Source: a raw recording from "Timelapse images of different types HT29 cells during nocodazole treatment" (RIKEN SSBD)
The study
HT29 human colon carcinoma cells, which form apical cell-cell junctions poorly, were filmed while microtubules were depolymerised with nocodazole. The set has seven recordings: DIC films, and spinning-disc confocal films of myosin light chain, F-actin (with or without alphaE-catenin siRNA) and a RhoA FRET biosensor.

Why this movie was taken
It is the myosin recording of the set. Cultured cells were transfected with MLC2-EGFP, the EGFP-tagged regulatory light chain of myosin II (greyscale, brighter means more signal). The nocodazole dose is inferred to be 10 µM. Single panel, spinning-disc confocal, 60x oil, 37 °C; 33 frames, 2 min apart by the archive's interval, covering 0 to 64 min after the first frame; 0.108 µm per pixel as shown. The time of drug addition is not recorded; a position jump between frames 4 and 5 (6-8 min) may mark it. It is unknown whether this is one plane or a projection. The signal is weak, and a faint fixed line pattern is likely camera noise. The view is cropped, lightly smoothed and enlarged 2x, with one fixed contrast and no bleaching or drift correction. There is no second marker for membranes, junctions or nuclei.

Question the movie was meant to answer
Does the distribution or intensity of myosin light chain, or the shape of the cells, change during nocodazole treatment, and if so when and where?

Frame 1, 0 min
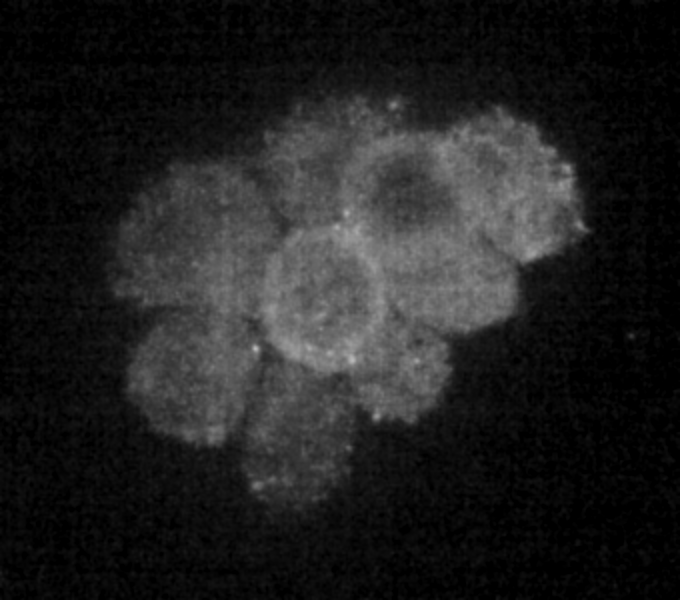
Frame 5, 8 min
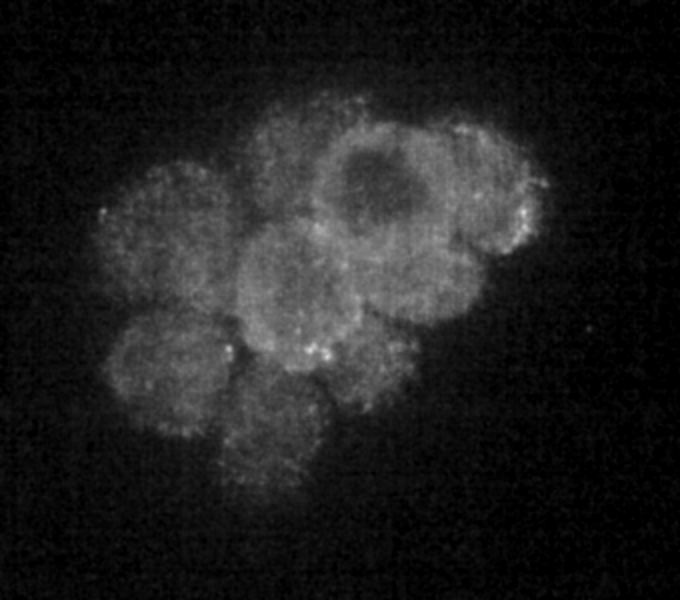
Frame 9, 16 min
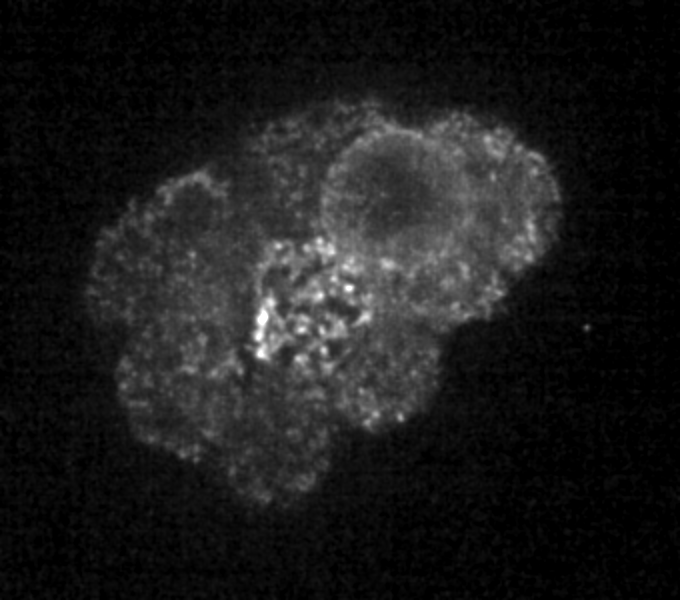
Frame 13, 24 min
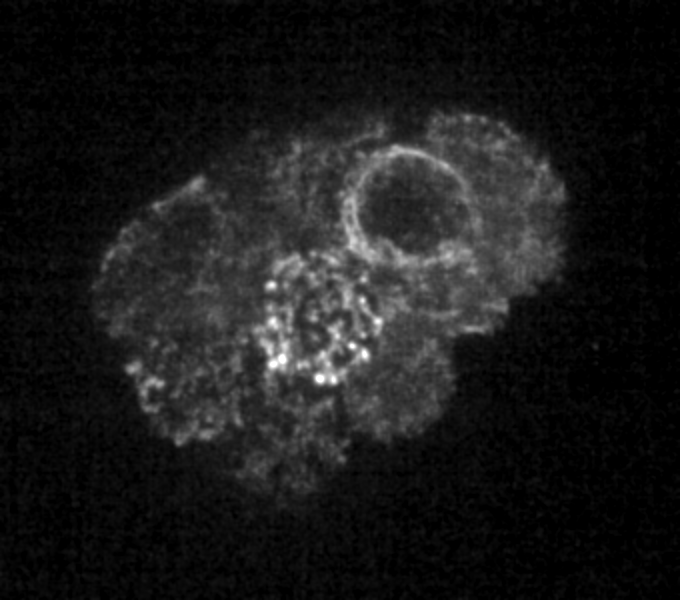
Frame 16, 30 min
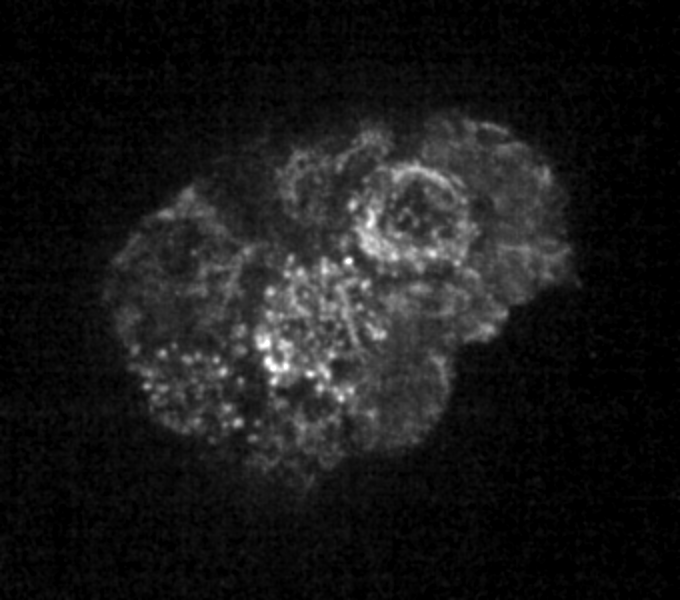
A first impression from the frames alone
Whole-cortex myosin assembly in one cell within one 2-min interval. Seen: at 8 min MLC2 is almost all haze apart from one contact cluster. At 10 min a beaded rim surrounds the whole cell with internal foci, and by 12 min it is a nearly continuous ring, while adjacent cells change little. Inference: this looks like a threshold switch acting over the whole cell rather than a front spreading from one contact, although a front faster than 2 min would be missed. Candidates are RhoA positive feedback, a calcium pulse through MLCK, a mitotic event in a rounded cell, or a stress or apoptotic response. Global drug exposure alone does not explain why this cell leads.

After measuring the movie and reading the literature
One cell's myosin ring assembles first and fastest
After a drug that dissolves microtubules, one of nine colon cancer cells gathers its diffuse myosin into a ring within about two to four minutes, while its neighbours respond more weakly, more slowly or mostly later; the authors already describe this contraction, but the passages read do not describe the differing timing.

Dissolving microtubules makes HT29 cells contract their myosin-rich cortex. Does one cell do this as a sudden, whole-cell switch? The switch itself cannot be tested here: there is no RhoA, calcium, DNA or microtubule marker, the drug time is unrecorded, and frames are 2 min apart. The second cell that forms a ring counts against it as a general rule.

The event is real in one of nine cells. In the central cell myosin contrast is flat for five frames, then reaches 2.4 times baseline at 10 min and 3.1 times at 12 min; 27 altered measuring circles give the same answer. Bright features go from 17% of the rim to 66% and 82%. Total signal rises modestly while the dim part of the cell falls, so this is mainly redistribution. The eight neighbours stay at 0.97-1.20 of baseline at 10 min, but four are up 23-56% at 12 min.

Could the recording have produced it? It is not known whether this is one plane or a projection. The frame before the event is probably slightly off-plane, so the safe statement is assembly in at most about 4 min. A general refocus does not explain one cell at 2.4-fold; a local tilt remains possible. Smoothing and fixed contrast apply to all frames alike, saturation underestimates peaks, and a hazy rim existed beforehand. The bright contact cluster did not visibly spread, but the rim is uneven at 10 min and a fast front could be missed.

Eight of nine cells eventually gain myosin contrast; one does not. Seven neighbours start 2-10 min after the central cell. The second round cell takes about 18 min to fill its rim. Nearer neighbours start later, which argues against an outward relay, with only seven cells. In the DIC movie, without myosin and at another dose, five cells or sectors start blebbing at frames 8 to 33, one of them abruptly. The FRET movie gave no usable timing.

The best explanation is ordinary nocodazole contraction through GEF-H1, RhoA and ROCK with unequal timing. That pathway is inferred from the source paper, PMC5705652, which reports that myosin networks shrink within 10 min and form a ring in cells surrounded by others. This accounts for the ring, not for why this cell leads. Rho positive feedback under nocodazole is known in U2OS cells and has been modelled as bistable, so a threshold is plausible, at about 15%. Mitosis, apoptosis and a brief calcium pulse fit poorly but lack markers.

What is left as new is small: the spread in onset and speed between cells, resting on one fast cell.

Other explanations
Likelihoods overlap: 1, 2 and the threshold are sub-mechanisms of nocodazole contraction.
1. Graded response that is simply fast in this cell (bright, enclosed, hazy rim present): about 50%. Against: the nearly as bright right-low cell (mean 91 vs 97) is slower and weaker. Not separable from a threshold at 2-min sampling.
2. Front faster than 2 min within the cell: frame 6 is uneven, so it is not excluded; no origin located. About 25%.
3. Relay from the central cell to neighbours: tested; in the seven responders, nearer cells start later, not earlier (Spearman -0.81, p 0.03, n 7). This argues against a simple outward relay, but n is tiny, onset depends on a 1.25x cut-off, and three neighbours start within 2 min of the central cell. About 3%.
4. Calcium/MLCK pulse: no sensor; contrast stays 18-24 for the next ~26 min, against a short pulse alone. About 5%.
5. Mitotic cell: looks round, no DNA marker, but it becomes an irregular contracted network to 64 min. About 5%.
6. Apoptosis or damage: no fragmentation seen in 54 min. About 3%.
7. Focus or plane change exposing an existing ring: frame 5 is somewhat off-plane, but the cell is 2.4x baseline including frames 1-4 while neighbours are 0.97-1.20. A tilt affecting one cell is not excluded. About 7%.

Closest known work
Nearest: PMC5705652 (opened in passages): same drug, cells and probe, reports the MLC2 ring in surrounded cells within 10 min. Left as new: only the unequal onset and speed between cells, with one fast cell.
PMC7710677 (opened in passages): U2OS; nocodazole raises cytosolic GEF-H1 and stimulates Rho and myosin pulses through Rho positive feedback. Differs: local repeated pulses, not one whole-rim ring.
PMC11966648 (opened in passages): model of that network with bistability and travelling fronts; theory only.
PMC2705188 (opened in passages): nocodazole makes non-adhering cells contract in all cell-cycle stages; microtubules lost within 4-8 min. No myosin ring onset.
PMC13559774 (opened in passages): microtubule drugs, GEF-H1, RhoA, myosin II contraction; no onset timing in passages seen.
PMC5716289: tried, not in the open collection.

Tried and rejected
Spread from the bright contact cluster: that sector barely grew, although a front under 2 min is not excluded. General focus or stage-jump artefact: neighbours 0.97-1.20 at frame 6. Outward relay: nearer neighbours start later. Switch-like speed as the rule: rejected, the second ring cell takes about 18 min to close its rim. FRET movie as timing: the warm-hue share rises at once in all four cells at frame 5 (e.g. 0.063->0.153, 0.127->0.250), partly as one-sided orange edges, at least partly registration or ratio artefact, so not used. A ring-fitting script gave no output. Fixed DIC circles mixed drift and floating cells; replaced by free-edge bands, where one isolated round cell gave a half-rise flag at frame 31 that background also gave, so it was not counted. My first draft said other cells took 8-30 min and neighbour delays were 10-25 min; a check corrects this to first rises 2-10 min later, and a check gives one weak cell (bottom) a 4-min rise.

